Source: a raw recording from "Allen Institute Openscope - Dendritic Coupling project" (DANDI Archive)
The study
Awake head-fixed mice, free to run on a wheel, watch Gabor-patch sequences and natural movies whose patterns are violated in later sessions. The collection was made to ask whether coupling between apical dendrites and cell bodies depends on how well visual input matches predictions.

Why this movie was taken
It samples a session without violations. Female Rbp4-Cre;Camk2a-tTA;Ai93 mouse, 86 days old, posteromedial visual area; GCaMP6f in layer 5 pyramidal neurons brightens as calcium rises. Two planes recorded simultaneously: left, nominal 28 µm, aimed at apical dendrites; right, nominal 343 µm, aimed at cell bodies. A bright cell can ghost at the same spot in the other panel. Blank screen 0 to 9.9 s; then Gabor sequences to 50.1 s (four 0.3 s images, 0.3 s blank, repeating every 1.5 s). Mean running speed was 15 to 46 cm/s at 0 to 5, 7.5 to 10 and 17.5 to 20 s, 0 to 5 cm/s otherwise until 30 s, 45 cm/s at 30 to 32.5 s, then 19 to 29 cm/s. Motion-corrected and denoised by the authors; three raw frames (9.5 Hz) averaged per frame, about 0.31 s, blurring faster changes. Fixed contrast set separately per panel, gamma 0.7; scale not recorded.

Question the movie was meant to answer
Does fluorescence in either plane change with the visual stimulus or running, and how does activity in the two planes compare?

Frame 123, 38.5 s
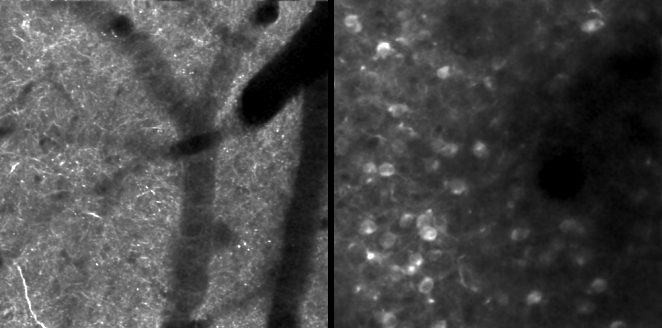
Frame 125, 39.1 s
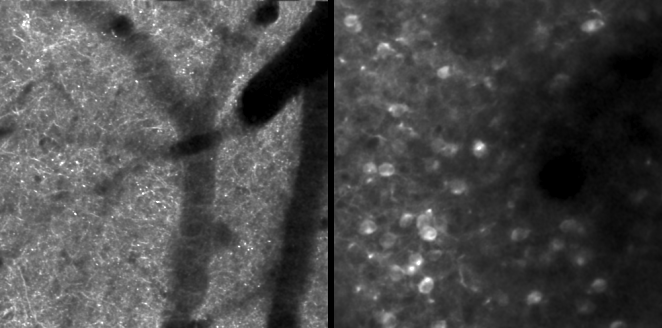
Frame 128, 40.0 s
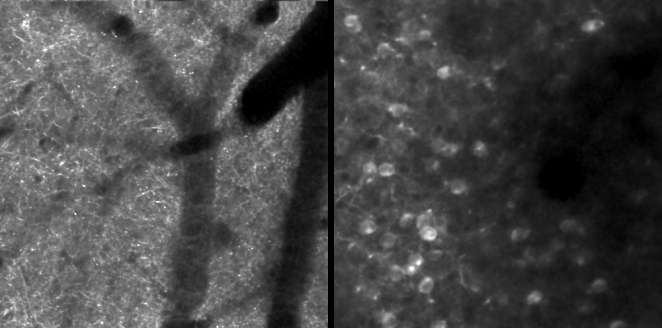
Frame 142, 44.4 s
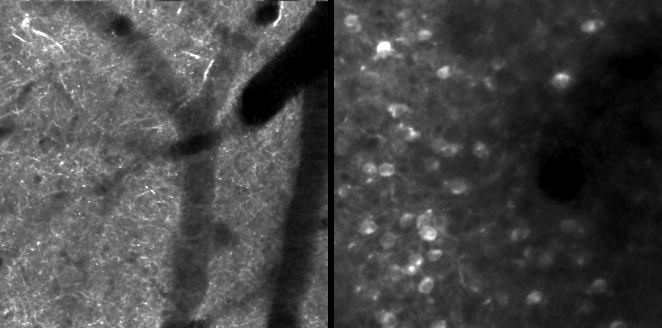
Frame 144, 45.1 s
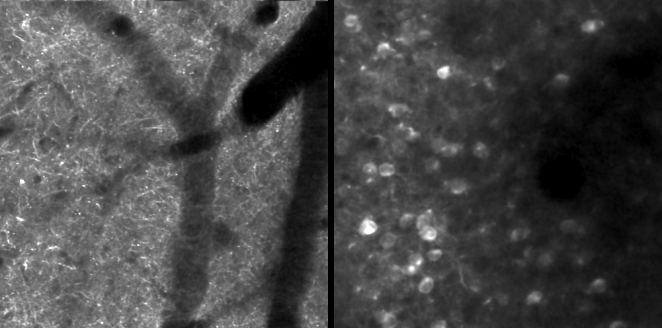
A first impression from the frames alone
A repeated soma-tuft partnership in which the tuft lights before the soma fills. The frames show the same tuft branches lighting with the same soma at 17.3, 25.5 and 42.6 s. At the last event the branches are already lit at 42.2 s, while the soma only saturates from 42.6 s and stays bright after the branches fade. The three events fall at different phases of the 1.5 s sequence, so a shared stimulus is a poor explanation for the pairing. Inference: one neuron with reliable soma-tuft coupling, whose third event may have begun in the tuft. Large somata are known to load calcium more slowly than thin dendrites, which could produce the same order.

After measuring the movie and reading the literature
One neuron's soma and tuft brighten together repeatedly
The same deep cell body and the same surface branches brightened together three times in 50 seconds and once in a recording 32 days later, so they probably belong to one neuron, but this movie is too slow and its bright pixels too clipped to show whether activity began in the branches.

First, what could not be tested: unbinned onsets, the trunk, and the rest of the session. The site where these events begin is therefore open.

A layer 5 pyramidal neuron sends an apical dendrite to the brain surface, where it branches into a tuft. The first reader proposed that one deep soma and one set of surface branches form such a neuron, and that at their last shared event the tuft lit first.

The partnership is real for this pair. Branch pieces chosen from the first two events lit again at the third, and soma and tuft rose together in 3 of 3 large events. Of 83 active deep spots this soma fits best, and no circular shift of the trace does as well. The branches are not a ghost of the soma, most cleanly at the third event. In a recording 32 days later, all six registered pieces rose together once, and the best-matching deep pixel lay within six pixels of the predicted soma; none of 1994 random placements of the branch mask matched it as well. I infer one neuron.

The order was misread in part. At 42.2 s, when the tuft was thought to lead, the soma was already at z 11. Its later saturation is clipping of the display. As a fraction of peak the tuft is nevertheless ahead of an unclipped soma rim in 2 of 3 events, not in the second.

Thin basal dendrites beside the soma offer a control. They too were ahead of the soma rim at frame 135, which suggests that fast loading of thin processes explains part of the lead. But the control is incomplete. A mask selected by likeness to the tuft gave 31%; masks chosen without it gave 16-26%, against 45% in the tuft and 9% in the rim, with noise of about 10%. The first event decides nothing. A survey of other neurons gave dendrites leading in 31 of 41 events but fading faster in only 22, with contamination. I put ordinary kinetics plus clipping at 0.7 and tuft initiation at 0.2. Averaging and denoising could shift onsets by a frame; they could not make the pairing.

Coupling is not one-to-one. In the later recording, 1 of 2 large events of this soma had no tuft signal. Stimulus phase is uninformative with three events.

The nearest paper, PMC6974354, already reports strong but asymmetric coupling in layer 5, somatic events that do not reach the tuft, and slower somatic kinetics. The dataset's record reports no result. What is left as new is one soma-tuft pair found again after 32 days, from a single coupled event. Raw 9.5 Hz frames over both sessions would settle the order.

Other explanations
1. Tuft-initiated event (0.2). For: tuft fraction exceeds soma fraction in 2 of 3 events here and in the later event, and exceeds the tuft-independent basal estimate at frame 135 (45% against 16-26%). Against: event 2 shows no lead; soma and basal dendrites are already up in the same frame 135; basal noise is about 0.1 of peak.

2. Different neurons co-driven by stimulus or running (0.04). For: locking is not excluded with three events. Against: first of 83 deep spots and above all 145 shifts; same pairing at the predicted place 32 days later, above 1994 random mask placements.

3. Optical crosstalk (under 0.02). The branches do not have the soma's shape or place, and their deep footprint is dark at event 3; brightening there at frames 57, 82 and 83 leaves events 1 and 2 less clean.

4. Processing of the raw data. Three-frame averaging and the authors' denoising could create or blur a lead of a frame or less, and the fixed contrast did create the late soma saturation. They could not create the pairing across two panels and two dates. Contribution to the order about 0.25; untestable without raw frames.

5. Strict one-to-one coupling. Holds for 3 of 3 somatic events here, fails for 1 of 2 in the later movie: frame 27 reached 61% of the partly clipped paired peak with tuft at 0.004, noise 0.006; shape matches the same soma, r = 0.97 for frames 28 and 137.

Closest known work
Nearest: PMC6974354 (opened in part): semi-simultaneous imaging of soma, trunk and tuft of single layer 5 neurons in awake mouse V1. Same: tuft-wide correlated events, strong coupling to the soma, slower rise and decay in soma than dendrites (differing decay attributed to calcium buffering), about 40% of somatic transients lost before the distal tuft, only 1.4% of tuft events without soma. This covers the pairing, the direction of the apparent order, the early fade and the soma-only event. Different: V1 rather than PM, sparse labelling. Left as new: only a return to one pair after 32 days, resting on one coupled event.

PMC13537764 (opened in part): frontal layer 5; tuft activity locked to the GO cue, somatic timing more variable. Population comparison in a task; related idea, different finding.

PMC10860604 (opened in part): somata and distal dendrites over days in V1, not of the same neurons.

PMC10192216 (opened in part): data descriptor of that set.

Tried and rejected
Crosstalk as the cause. rec_15985693 as a next-day repeat: left panel is the deep plane. Survey of other soma-tuft candidates: both orders occur, but matches were picked post hoc, often from one shared event, so not used. Individual basal pieces: several contaminated by neighbours. Tuft-correlated basal mask: it favours tuft-like pixels, so independent masks were run and weakened the control; one of the six (877 px, noise 0.015) was too noisy to use. Survey of dendrites around other somata: 31 of 41 lead, 22 of 41 fade faster, contaminated, not relied on.

